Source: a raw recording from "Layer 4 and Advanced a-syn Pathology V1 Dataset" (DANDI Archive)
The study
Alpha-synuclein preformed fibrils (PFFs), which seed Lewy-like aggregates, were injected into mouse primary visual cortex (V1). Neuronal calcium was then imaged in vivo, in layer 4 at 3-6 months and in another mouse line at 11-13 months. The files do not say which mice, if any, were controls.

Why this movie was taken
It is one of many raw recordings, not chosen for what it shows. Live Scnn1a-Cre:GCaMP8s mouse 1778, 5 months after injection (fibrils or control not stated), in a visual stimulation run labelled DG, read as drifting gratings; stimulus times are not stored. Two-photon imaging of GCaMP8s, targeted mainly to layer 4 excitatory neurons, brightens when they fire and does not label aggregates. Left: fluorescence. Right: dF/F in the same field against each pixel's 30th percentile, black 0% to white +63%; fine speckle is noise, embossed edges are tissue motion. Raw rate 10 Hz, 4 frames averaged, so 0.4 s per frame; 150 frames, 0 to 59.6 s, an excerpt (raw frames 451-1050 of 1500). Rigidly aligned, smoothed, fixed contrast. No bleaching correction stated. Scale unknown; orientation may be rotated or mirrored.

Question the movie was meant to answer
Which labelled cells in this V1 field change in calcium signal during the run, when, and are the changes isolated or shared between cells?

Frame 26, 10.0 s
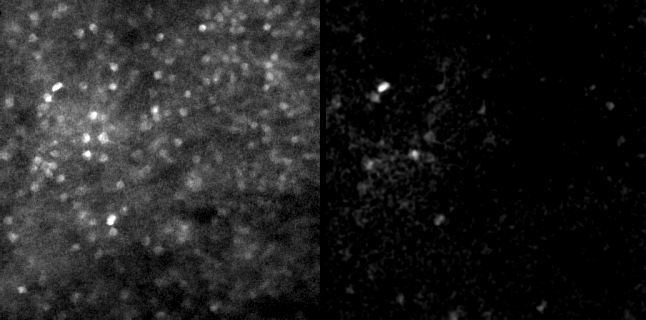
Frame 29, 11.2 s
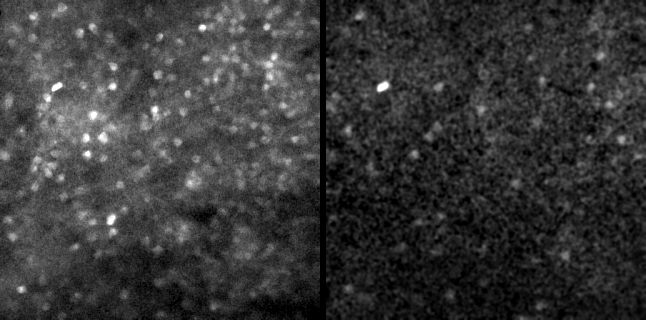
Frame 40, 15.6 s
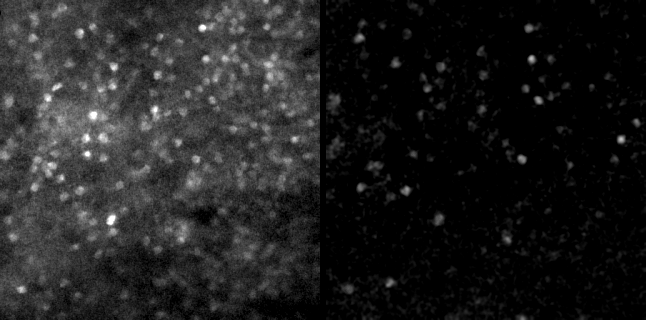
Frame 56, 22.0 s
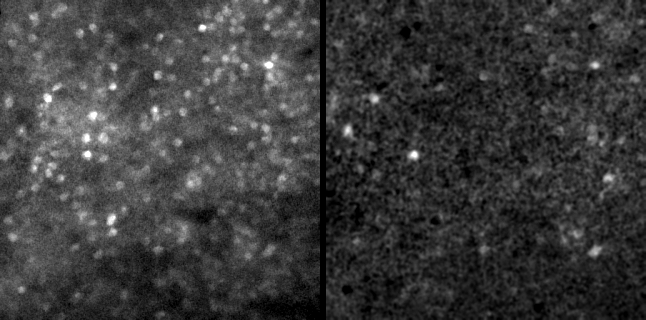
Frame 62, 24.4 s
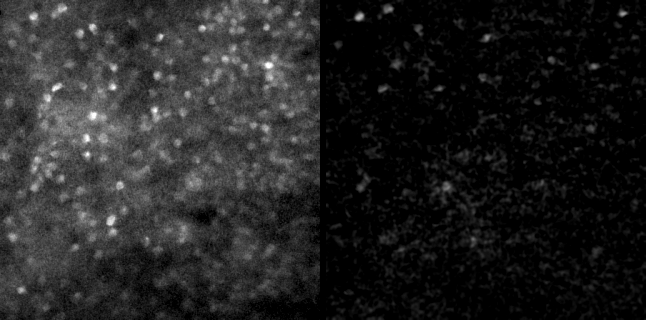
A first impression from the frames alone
Neighbouring upper-right neurons take turns: one is at or below its baseline while another is active, with slow hand-offs between them. In the dF/F close-ups the pair's brighter member looks like a black disc at 6.8, 11.2 and probably 49.2 s. At those times the lower neighbour (6.8, 49.2 s) or the upper neighbour (11.2 s) is raised. The pattern reverses at 35.2 s, when the pair is bright and a dark spot lies near the lower neighbour. The pair member dominates from 20.4 to 37.2 s. The upper neighbour stands out from about 38.8 to 47.6 s and again at 59.2-59.6 s, and the lower neighbour from 49.2 to 51.6 s. Different stimulus tuning could do this, as could local competition through inhibitory interneurons (inference). Overlap at 38.8-41.2 s shows the exclusion is not absolute. A small axial shift could also swap two overlapping somata at different depths, although the lower neighbour is about two soma widths away and distant somata keep their pattern. The notes treated these cells separately and did not report the alternation.

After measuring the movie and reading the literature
Two neighbouring visual neurons are slowly out of phase
In one group of four tightly packed mouse visual-cortex neurons, one of the six pairs tended to be active at different times over one minute, but both cells also resembled cells far away, so ordinary mixing of differently driven neurons is more likely than neighbours silencing each other, although the cause is untested.

Before the argument, the limits. No stimulus order, pupil, running, z-stack, perturbation or full recording is available, so the cause cannot be established. One test that I could run did not support my preferred account.

What is seen: among four packed somata, one pair of six alternates. B, the brightest, is active from about 19 to 42 s; D, about two soma widths below, is active before 16 s and most strongly near 50 s. Their neuropil-corrected correlation is -0.56, lower than all 135 time shifts, and similar in both halves of the movie. It is the lowest of 62 near active pairs (familywise p 0.02-0.03). Exclusion is partial: B is active during 0 of 4 strong D events but 3 of 5 when weaker ones are counted.

The first reader's account is otherwise too broad. Five of six pairs do not alternate, and B and C rise together. The disc at 6.8 s is C rather than B alone, and at 11.2 s three cells are raised while B is hardly depressed. The black look comes from the 30th-percentile reference. Main episodes are separated by about 3.6 and 6 s.

Processing matters. Four-frame averaging hides fast exclusion, and a 60 s excerpt with one B plateau gives only 13-17 effective samples. In-plane motion is small and does not explain the pair, but a slow component of quiet pixels tracks B, so focus change remains possible.

My reading, about 60%, is intermixed cells with different slow or stimulus-related drive. D resembles cells over 50 px away, which also oppose B; D-like far cells chosen in one half stay D-like in the other (6 of 8 and 7 of 8). Negative pairs are not significantly commoner nearby here. Against it, removing shared distant components weakens B-D no more than time-shifted components do (p 0.10 at best), held-out D-like cells oppose B in only 6 of 8 and 4 of 8 cases, and no far pair is as negative. Coincidence is the main rival, about 25%; local competition about 7%.

A shared 4.0 s rhythm appears in four of four grating runs and not in the one spontaneous run, so it probably marks trials. B does not follow it and D does so weakly, so tuning is not shown for this pair.

Nearest published work is slow-only opposition among cortical neurons (PMC6458908), with intermixed V1 tuning. What remains new is one example pair. No source paper was found.

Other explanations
1. Coincidence of two slow traces, in a pair chosen by eye in a 60 s excerpt. FOR: effective n 13-17, near zero within one third, one B plateau, no fast component, similar pairs in 4 of 4 other movies. AGAINST: familywise p 0.02-0.03, similar in both halves. About 25%.

2. Local competition. FOR: lowest near pair, no far pair lower; far components do not explain it significantly; a near-pair excess in 1 of 5 movies. AGAINST: D's pattern is shared with distant cells, fast correlation is zero, hand-offs are 3-6 s apart, 5 of 6 pairs do not alternate. Perturbation not possible. About 7%.

3. Focus change. FOR: no z-stack; a slow component of low-variance pixels tracks B (-0.75) and D (0.49), though it could also be neural signal. AGAINST: 10-frame image blocks correlate 0.97-0.98; B-D -0.47 after removing motion, sharpness and the first two such components; C, between B and D, follows B. About 6%.

4. Neuropil subtraction or display baseline. The relation exists without subtraction (-0.46); the percentile baseline makes the black-disc look. As cause of the correlation, about 2%.

5. Fibril effect: not testable; injection status is unstated.

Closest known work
Nearest: PMC6458908 (opened, passages). In mouse medial prefrontal cortex many neurons oppose the population on slow but not fast timescales, largely with arousal; it cites opposite groups in V1. Same: slow-only opposition. Differs: spikes, area, pupil measured, no neighbouring pairs. Left as new: only one illustrative adjacent layer 4 pair, with no shown mechanism.

PMC4974656 (opened, passages): mouse V1 tuning is diverse but weakly clustered, length about 40 µm. Same: differing neighbours expected. Differs: tuning measured. The weak clustering mildly predicts similar, not opposed, neighbours.

PMC5078743 (opened, passages): salt-and-pepper mixing and weak vertical clustering, including layer 4. Differs: anaesthetised, known stimuli.

PMC10774145 (opened, passages): photoactivated ensembles suppress cells beyond 30 µm and activate closer similarly tuned cells. Causal; scale is unknown here.

PMC7604497 (opened, passages): theory of feature-specific suppression, citing Chettih and Harvey 2019 (PMC6682407, tried in a check, not available).

PMC8643497 (opened, passages): fibril-seeded mice, layer 2/3 somatosensory cortex, raised whisking-linked correlations; no alternation in passages read.

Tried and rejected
1. Turn-taking as a rule for the cluster: 1 of 6 pairs.
2. Local excess of negative pairs: absent here (p 0.22), present only in rec_16239270 (17.4%, null 4.9%), not pursued.
3. Shared far components as a full account of B-D: not significant against time-shifted components (p 0.10-0.84). My earlier use of the drop to -0.21 as support is withdrawn.
4. Motion and sharpness as the cause: rejected; focus not fully excluded.
5. Repeat of stimulus identity: 5- and 8-trial lags raised in the main movie (z 3.3, 3.6), inconsistent elsewhere (clipped traces).
6. Same cells in other sessions: no match.
7. First saturation fix overflowed; key statistics redone in checks.

